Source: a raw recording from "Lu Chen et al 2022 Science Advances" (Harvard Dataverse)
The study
Six awake, head-fixed mice were each filmed in six sessions, with air puffs, heat or von Frey filaments applied to the face, whiskers intact or trimmed off. A miniscope imaged brain calcium while a camera filmed behaviour; the authors' code scores stimuli, whisking and wiping.

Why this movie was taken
It is one of these sessions, excerpted without selection for content, so it may be uneventful. C57 mouse c2h2, whiskers trimmed, stands on a wheel; innocuous air puffs (up to 1 s) are hand-delivered to the whisker pad every 20-30 s. Puff times were not deposited; the tool or a fingertip may enter the camera view. One-photon imaging of synapsin-GCaMP6f, layer 2/3 barrel cortex around C2. Large left: smoothed local dF/F, brighter = more calcium, broad background changes subtracted (black = each pixel's 30th percentile, white = +7.2%); vessel outlines there can come from motion or blood volume. Top right: raw fluorescence, same field, half size. Bottom right: mouse. 160 frames, 0.2 s each (mean of 4), 117.0-149.0 s of 11 min; brain panels rigidly motion-corrected. Whisk cycles are not resolved; camera-brain sync is approximate, sub-second lags unreliable. Pixel size unknown.

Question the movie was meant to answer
Does calcium activity in this field change over time, where, and is any change related to visible stimulation or movement of the mouse?

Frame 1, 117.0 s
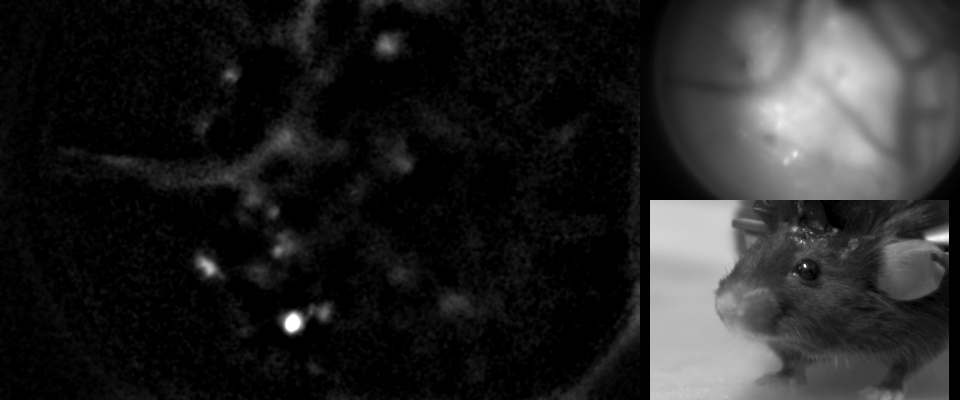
Layer 2/3 of barrel cortex is at a sparse level of activity as we join the session: a handful of compact, soma-sized spots exceed their own baseline while most of the field stays near it. One cell, or a tight cluster, reaches the top of the dF/F range, with a few weaker ones scattered around it. GCaMP6f brightens when spiking opens voltage-gated calcium channels, and it decays over hundreds of milliseconds, so each spot probably reports recent spikes; the synapsin promoter labels neurons without separating excitatory from inhibitory.

Normally, deflecting a follicle excites trigeminal afferents, which relay through brainstem and thalamus to layer 4 and then layer 2/3, where touch typically recruits only a minority of cells. With the whiskers trimmed, a puff can still drive skin, fur and whisker stubs, and arousal or self-movement can add to the response. The session tests whether such innocuous input changes this population.

The mouse stands with its eye open and no tool near the whisker pad, so the present activity has no visible external trigger. Its snout is softer than its eye, perhaps from small facial movements or just focus. The branching outline follows a surface vessel, so it more likely reflects blood volume or residual motion than spiking.

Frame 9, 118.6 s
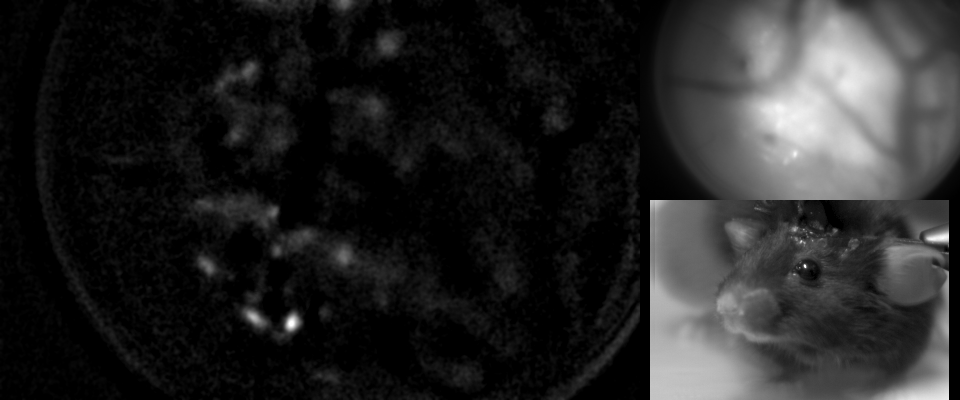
The active population reshuffles while the whole field brightens as the mouse starts to move. The brightest soma-sized source only begins to leave saturation at 118.6 s. From about 117.8 s a source beside it climbs steadily, and another brightens by 118.4 s, which fits spiking in different neurons. An elongated pair above the horizontal vessel and a short patch near the vessel branch flare at about 118.0-118.2 s and are already fading, so those cells probably fired only briefly.

The forelimbs leave their stance and blur from about 117.4 s, probably stepping. Over the same second, raw fluorescence averaged across the field rises by about 7%. The local dF/F panel subtracts such broad changes, so its mostly dark field does not exclude wide recruitment. In other mice, running with whisking raised calcium in most layer 2/3 barrel neurons without touch [PMC6565743]; neuropil calcium is therefore a plausible source here, though a focus shift could contribute.

A white hand first enters beside the body at 118.2 s, after this brightening began. At 118.6 s a dark rounded mass appears behind the snout, probably the mouse's own trunk swinging round as it turns. No facial contact is visible.

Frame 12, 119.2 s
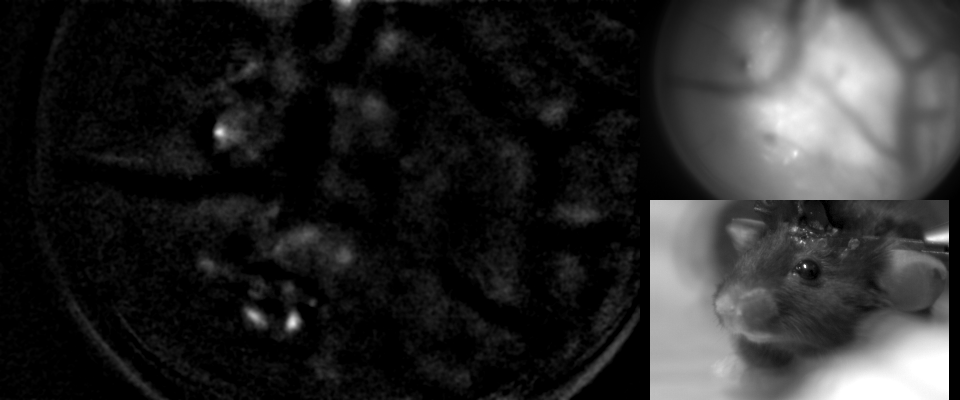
The mouse moves more vigorously and the cortex stays broadly brighter, while the compact pattern changes only locally. Raw fluorescence across the field holds about 8% above its level at 117.0 s, a rise that the local dF/F panel removes; neuropil calcium during movement is a plausible cause, though not the only one. The two brightest soma-sized sources stay well above baseline, consistent with continued spiking, whereas the patch near the vessel branch fades. One compact source switches from faint to bright across 119.0-119.2 s. A neuron probably began firing there, although the spot borders a small dark point in raw fluorescence.

The near ear turns from 119.0 s and a pale paw appears beneath the chin. The dark mass behind the head shows fur and sits behind the far ear, so it is almost certainly the trunk swinging out while the head stays fixed. The mouse is turning its body as the hand, briefly withdrawn, comes back beside it. Arousal or postural adjustment could drive both movement and spiking; no facial contact is visible.

The horizontal vessel starts to look dark because the tissue beside it has brightened while the vessel has not, so its shadow is deepening. Added blood volume could do this.

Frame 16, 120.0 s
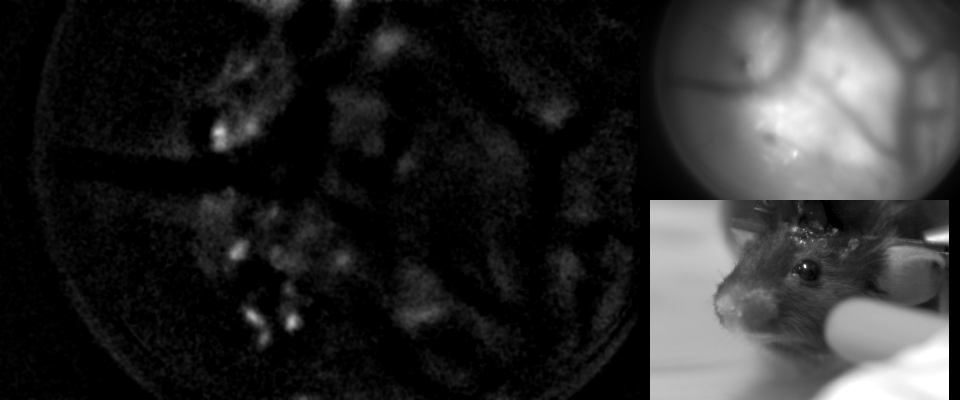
The active set is being refined locally as the experimenter's hand approaches, on top of a broad brightening that peaks now. One compact source, below the horizontal vessel and above the pair of bright cells, rises across 119.8-120.0 s, and a second small spot appears beside that pair. Both probably reflect newly firing neurons. The source that lit up above the vessel at 119.2 s persists while fainter signal spreads around it, perhaps from neighbouring cells or out-of-focus neuropil. Raw fluorescence over the whole field is about 9% above its level at 117.0 s, so the movement has coincided with a wide change that compact sources alone do not show.

A rounded, fingertip-like object sharpens beside the cheek from 119.6 s, joined to the pale hand. The trunk still shows behind the far ear, so the mouse remains turned. The whisker pad stays uncovered, no fur is visibly indented, and the eye remains open without a flinch, leaving contact or a puff unproven. The new spots could reflect arousal, ongoing movement or chance.

The vessel shadow keeps deepening relative to the tissue beside it. Arterial dilation is known to follow locomotion in somatosensory cortex [PMC7556878], so added blood volume fits better than the very small brain displacement left after alignment.

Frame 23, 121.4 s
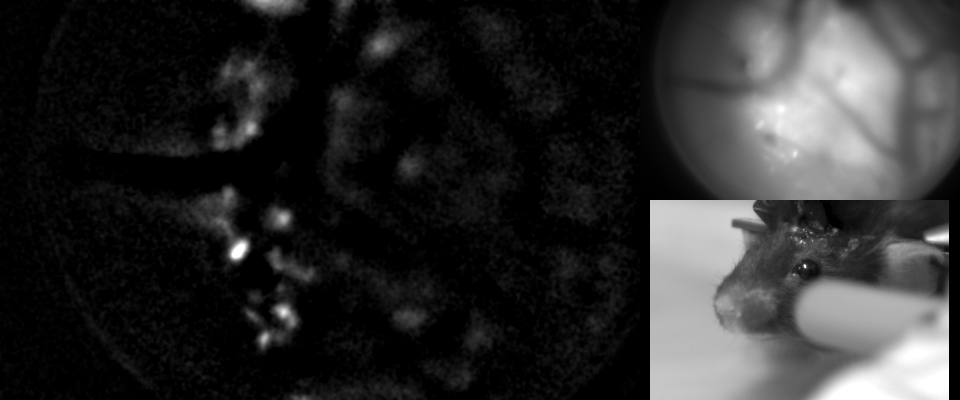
Layer 2/3 activity concentrates into a small group of neurons as the experimenter's hand advances along the cheek. The compact source below the horizontal vessel climbs to the top of the range by 120.6 s and stays there through 121.4 s, so repeated spiking is more likely than a single brief burst. A neighbour becomes distinct by 121.0 s, and the former pair now resolves into several bright points, probably more active cells. Meanwhile the broad brightening eases by about 3% between 120.0 and 121.2 s, as the large turning movement ends, so the local and wide signals part company here.

The first source was already rising before the object's clear advance, so the advance did not start it; the neighbour's rise overlaps it. The smooth, blurred object could be a gloved finger or puffer nozzle. By 121.4 s it overlaps the lower eye from the camera's viewpoint, but shows no definite contact or fur deflection. The exposed upper half of the eye stays open while the near ear turns back, perhaps through alertness.

The horizontal vessel's shadow is deepest at about 121.0-121.2 s, roughly 2 s after the vigorous turn, and the vessel itself dims in raw fluorescence. That delay fits a blood-volume response to the earlier activity or movement.

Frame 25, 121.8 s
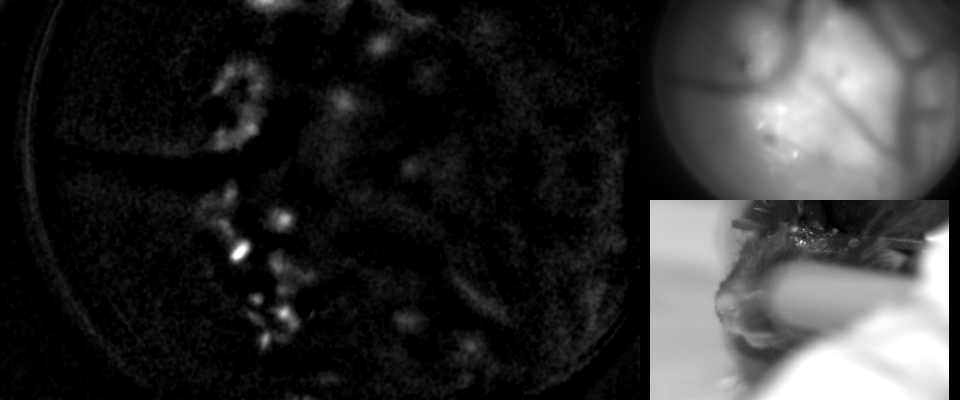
The mouse now blinks and tenses its face, the strongest evidence so far of a puff or touch. At 121.6 s the object covers only the lowest part of the eye, yet fur lies where the open upper eye was and only a glint remains, so the lids have closed. By 121.8 s the near ear has folded back and pale furrows cross the whisker pad and mouth, as if air parts the fur or facial muscles contract; the object now hides the eye. Trigeminal input can drive a reflex blink through the brainstem without cortex, though looming or startle could also explain it. In other sessions of this study, where the eye stays in clear view, the tool's arrival at the face is likewise followed by lid closure. The puff itself cannot be seen.

The saturated neuron and its neighbours persist from before this reaction. One source beside the vertical vessel branch starts to rise from 121.6 s and another, far below the horizontal vessel, flares at 121.6 s, perhaps newly firing cells. Raw fluorescence across the field climbs about 2% from 121.4 to 121.8 s. This could be a wide calcium response, but body movement resumes at the same moment, so the two cannot be separated.

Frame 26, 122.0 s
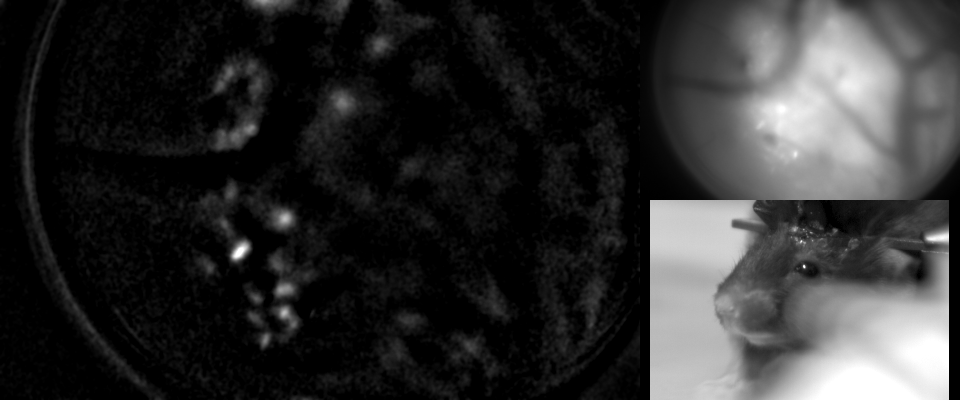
The experimenter's hand drops away from the face and the mouse's lids reopen, while layer 2/3 shows only a few small local changes. The eye is now clear of the object but only a little more than half its open area shows, so the lids are still parting. With the loss of the upper eye at 121.6 s, this supports a true blink lasting roughly 0.4 s. The near ear remains folded back and the whisker pad still bulges with a pale rim, suggesting sustained facial-muscle tone. A puff or touch is the likeliest trigger, given the hand's timing, but contact stays out of view.

The saturated neuron and its nearest neighbour keep firing as before the approach. The source beside the vertical vessel branch, which began rising with the blink, reaches its peak, and a small source far below the horizontal vessel brightens sharply. A few newly active cells fit a sparse facial response, though similar turnover was already under way before it. Raw fluorescence across the field stays raised.

Faint mottled signal spreads through the opposite half of the field, forming bands beside vessels while the edge rim stays bright, so displacement, blood volume or weak neuropil could explain it.

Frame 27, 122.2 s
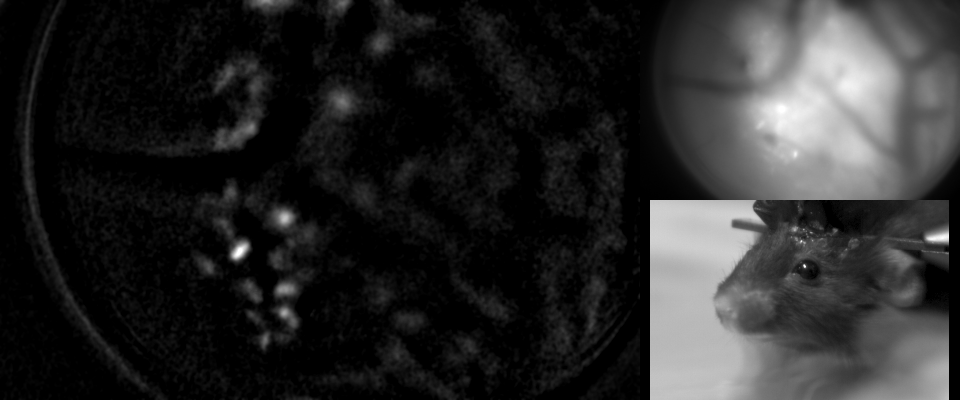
The mouse's eye is open again as the hand leaves the face, but its ear has changed posture. The pinna is now fully in view above the hand and forms a narrow, folded cup instead of the broad shield seen before the approach, so the ear really was drawn back and stays back. Blink, ear retraction and facial tension together form a defensive reaction, most simply explained by a puff or touch, though looming remains possible. The cheek fur lies smooth again, and the whisker pad's pale lower rim weakens as facial muscles relax or the hand reflects less light.

Layer 2/3 carries most of its earlier activity through this reaction. The dominant neuron stays near the top of the range, its neighbour beneath the vessel branch brightens again from its dip at 121.6 s, and two sources that rose after the blink are still bright. GCaMP6f rises within about 0.1-0.2 s of spiking, so these could belong to a sparse response; the loose camera-brain timing and the turnover already present prevent a firm link. The mottled signal in the opposite half does not strengthen into compact sources, while raw fluorescence over the whole field remains high as the mouse moves.

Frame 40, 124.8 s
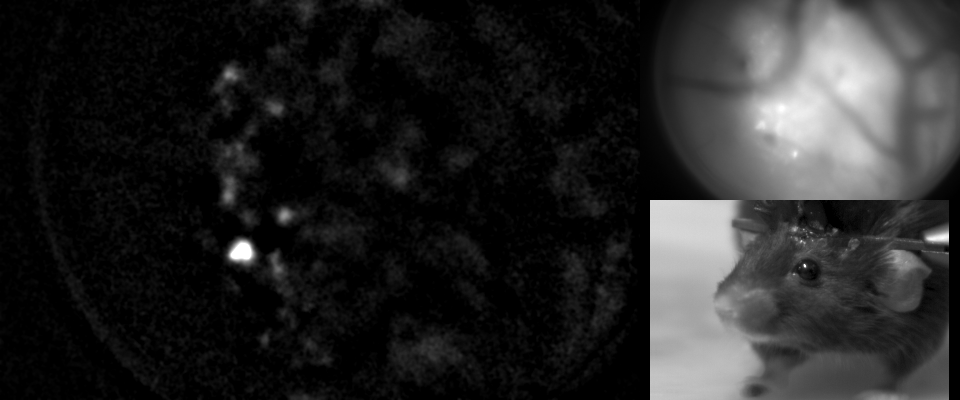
After the blink, layer 2/3 briefly adds several sources and then narrows to one dominant cluster as the hand withdraws. The neighbour beneath the vessel branch reaches the top of the range at 122.8-123.2 s, and at least three weaker sites flare and fade between 122.4 and 123.4 s, about 1-1.5 s after the lids closed. They may be late or arousal-driven firing. The dominant source roughly doubles in area from 122.8 s and its centre moves toward one side, more than brain motion allows, so an adjacent neuron has probably joined it. Thereafter the neighbour dims and the cluster below thins to a faint strand over seconds, so firing probably tapers.

The horizontal vessel's shadow deepens again, peaking at about 123.2 s, some 1.5 s after the blink, and the vessel dims in raw fluorescence before recovering by 124.8 s. Such a delayed, rapid swing fits a blood-volume response to the activity or movement at the blink. The diffuse arc beside the vessel changes with it and is weak evidence of spiking.

The hand no longer covers the ear by 122.6 s; the eye stays open and the ear stays folded back. A paw keeps appearing beneath the head until a forelimb is planted at 124.8 s, so stepping or lasting arousal could sustain this firing.

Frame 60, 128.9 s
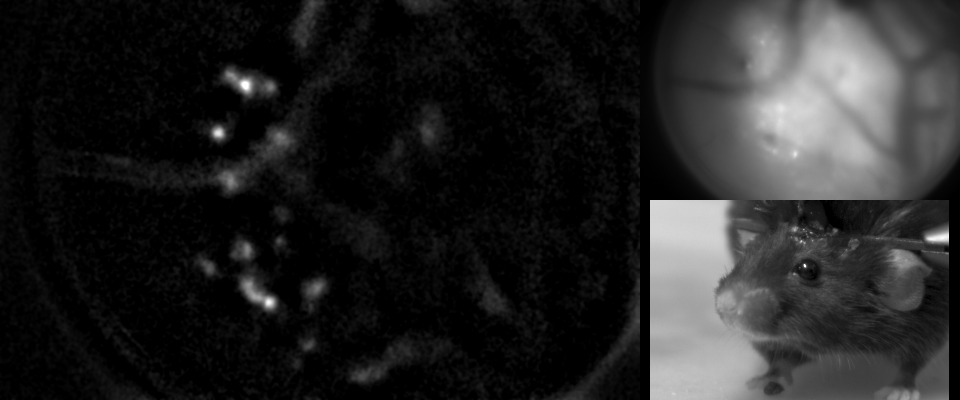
The mouse comes to rest at about 125.5 s, and the broad fluorescence of the field falls while local activity passes from one dominant cluster to several other neurons. Raw fluorescence drops by about 8% between 124.8 and 128.9 s, undoing most of the rise that came with movement. Lower arousal and less movement-related input could reduce neuropil calcium, though focus may contribute.

The dominant source is still at the top of the range at 125.5 s, then dims steadily to a modest spot by 128.9 s. That takes seconds, far longer than one GCaMP6f decay, so firing probably tapered rather than stopped abruptly.

An elongated pair just below it rises by 126.3 s and persists, and a source beside that pair strengthens through 127.5 s. A separate group above the horizontal vessel brightens sharply between 128.3 and 128.9 s, with matching new points in raw fluorescence, which supports spiking in different neurons. No hand is in view and no puff or touch is visible, so rest itself permits strong local firing.

The horizontal vessel looks brighter than its baseline in the local panel because the surrounding tissue has dimmed more than the vessel has. Its shadow relative to that tissue is shallow, consistent with less blood volume at rest.

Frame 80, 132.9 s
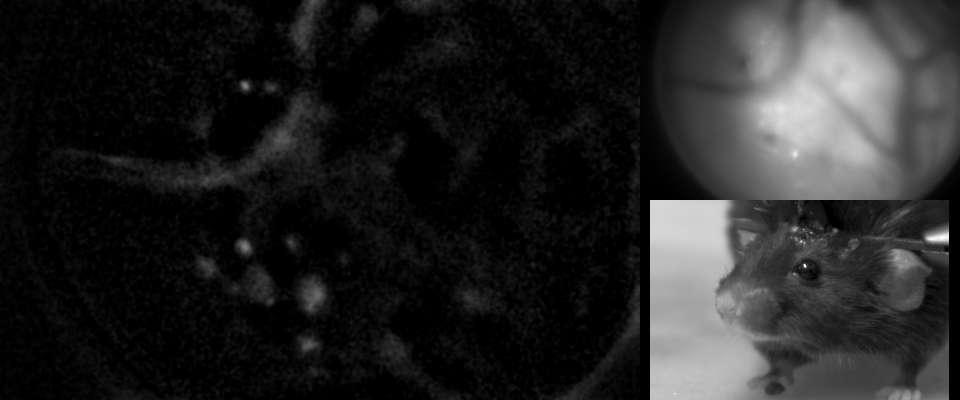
Layer 2/3 becomes quieter as the mouse stands still, but its neurons do not fall silent together. In the group above the horizontal vessel, one cell has almost faded by 130.3 s, while the brightest source shrinks to a single point and weakens over about 4 s. The first decline could largely be GCaMP6f decay after a brief burst; the slower one suggests that sparser spiking continued. The elongated pair below the vessel also loses its bright core, leaving a diffuse patch that may be weak activity or out-of-focus signal.

The formerly dominant source fades further by 130.9 s. A compact spot then brightens at 131.5-132.3 s at one edge of the old cluster, smaller and off its centre, so a neighbouring cell within that cluster is more likely than the whole group resuming. The source beside the pair persists and broadens.

No hand appears, and the eye, snout and paws barely change, so ongoing circuit activity explains this turnover best. Raw fluorescence over the field sits at its lowest of the excerpt so far, consistent with low arousal-related calcium. The vessel still looks bright in the local panel because this surrounding tissue is dim, and its shadow is shallow, compatible with a low resting blood volume.

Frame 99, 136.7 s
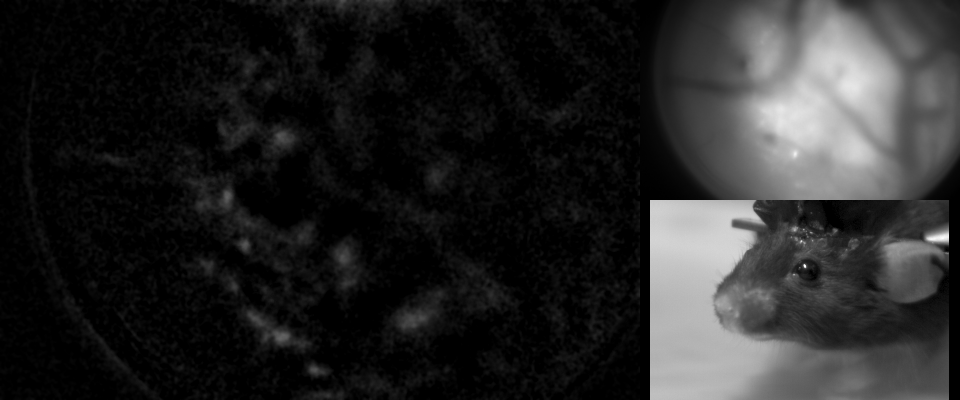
A brief burst in a few layer 2/3 neurons peaks well before the mouse moves, and the movement that follows brings a broad brightening rather than many compact sources. One compact source below the horizontal vessel jumps from modest to saturated by 133.5 s, as an elongated neighbour also brightens. The source then dims over about 2 s, too slowly for one short burst plus GCaMP6f decay, so sparser spiking probably continued. A spot at the vessel bend, already present, peaks at about 134.3 s and lasts beyond 135.5 s, perhaps another neuron, although the bright vessel outline beneath it complicates that reading. A site far below peaks at 135.3 s, as stepping begins.

The mouse is still through 135.1 s. From 135.3 s its forelimbs leave their stance, and by 136.1-136.7 s the near ear has opened outward, suggesting stepping with alertness. No hand or tool appears, so the movement looks self-initiated.

Raw fluorescence across the field rises about 5% over the next 1.5 s, so self-generated movement alone can produce the wide change seen near 118 s. The vessel's bright outline fades mainly because the tissue beside it brightens, with only a slight deepening of its shadow by 136.7 s. Diffuse new patches remain weak evidence of local spiking.

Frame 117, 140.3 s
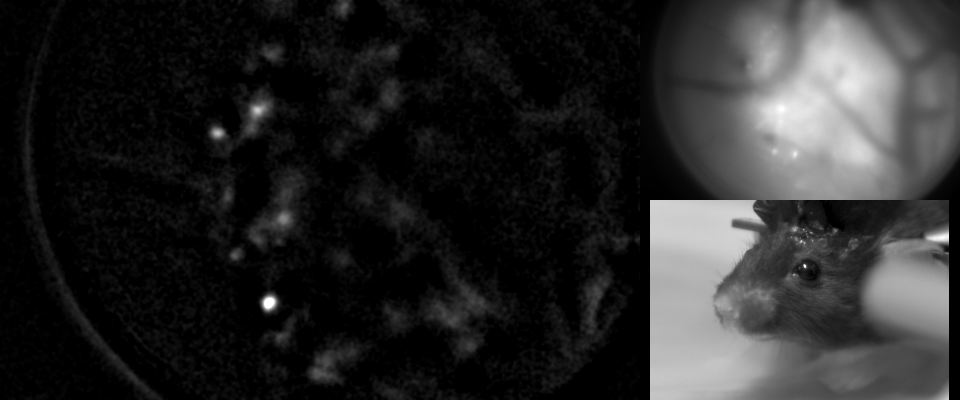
A few layer 2/3 neurons join in while the mouse keeps moving, and they do so before the experimenter's hand returns. One compact source far below the horizontal vessel emerges by 137.9 s, saturates by 138.5 s and stays there through 140.3 s without changing place, so one neuron, or a tight pair, is probably spiking repeatedly. Two sources above the vessel become bright by 139.1 s and persist, while older spots along the same strip dim. Compact turnover is selective, but raw fluorescence across the field also climbs a further 2-3% by 139.3-139.9 s, so a wider, diffuse component accompanies the movement.

A pale paw comes and goes below the head, supporting the stepping suggested earlier. Locomotor arousal or self-generated touch could therefore drive these cells, as running raises layer 2/3 barrel activity in other mice [PMC6565743]. Resting activity showed similar turnover, so the link to any single neuron remains tentative.

A rounded object, the same hand or puffer, first blurs across the lower ear at 140.1 s and is clear there at 140.3 s, too late to have started these responses; no flinch is visible. Signal along the diagonal vessel rises, then breaks up, which may reflect displacement or blood-volume change more than spiking.

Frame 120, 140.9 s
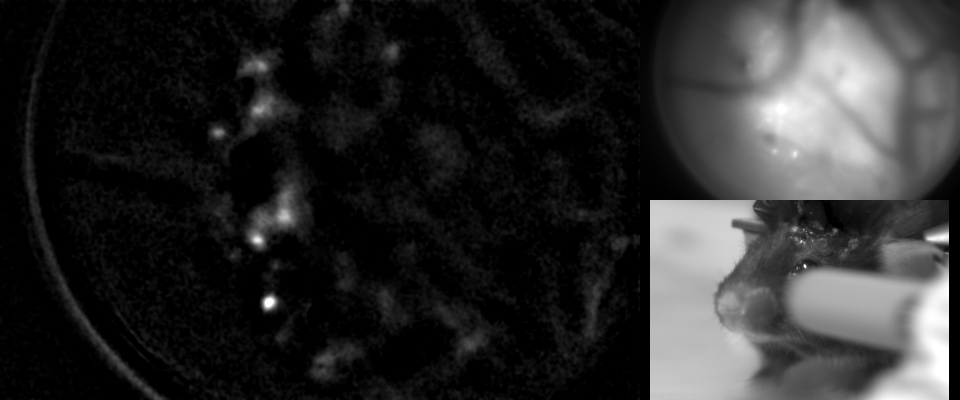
A small set of layer 2/3 neurons is recruited as the object advances over the cheek, but the timing does not yet separate touch from ongoing movement. Below the horizontal vessel, an elongated patch strengthens by 140.7 s and a compact source beside it turns bright at 140.9 s. The saturated neuron nearby stays in place, so a simple brain shift is unlikely to create that spot, and new spiking is more likely. Above the vessel, another group brightens over 140.7-140.9 s while a neighbouring cell dims, so turnover remains selective.

The object, a smooth rod or gloved finger joined to a bright hand, reaches the lower eye by 140.9 s. The eye's visible upper part stays open, so its partial loss is occlusion, not a blink. The whisker pad remains uncovered, with no clear fur deflection, and the forelimbs keep changing position, so arousal or stepping could contribute.

The diffuse lower patches fade and faint vessel flanks appear by 140.9 s, again favouring displacement or blood volume there.

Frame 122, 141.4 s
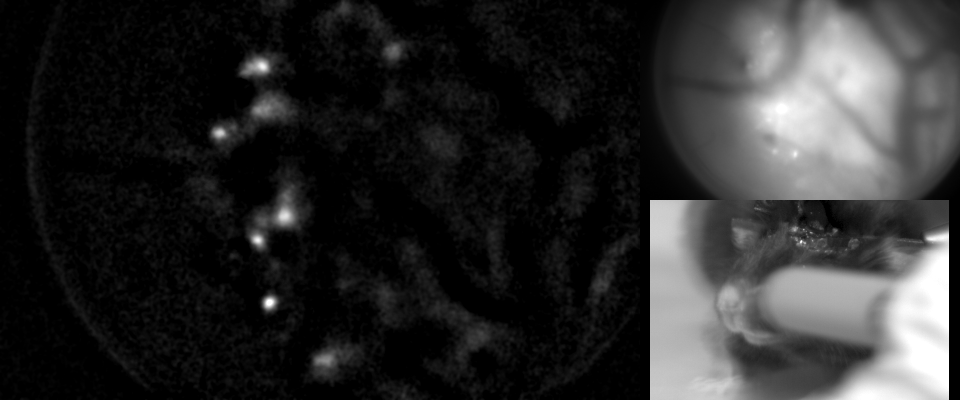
The mouse blinks again as the object moves onto the rear of the whisker pad. By 141.4 s the eye shrinks to a faint glint above the object, whose edge has risen only slightly, so the lids are closing, as they did at 121.6 s. The ear draws back, pale furrows cross the nose and mouth, and the trunk and far ear swing into view behind the head. The two reactions are about 20 s apart, which suits the 20-30 s puff schedule, so a puff is the likeliest trigger; touch, looming or startle cannot be excluded because fur contact is hidden.

Two compact sources above the horizontal vessel brighten over 140.9-141.4 s, and a third, far below it, condenses from a weak patch. Spiking in a few neurons would explain this, but the first of these rises began by 140.8 s, before the clear facial change, so arousal, movement or the approach may contribute. The previously saturated neuron only dims slightly.

Raw fluorescence across the field rises by about 2% between 140.7 and 141.4 s, much as it did at the first blink. A wide calcium response is possible, although the body swing occurs at the same time. Faint bands between vessels could reflect blood volume or motion.

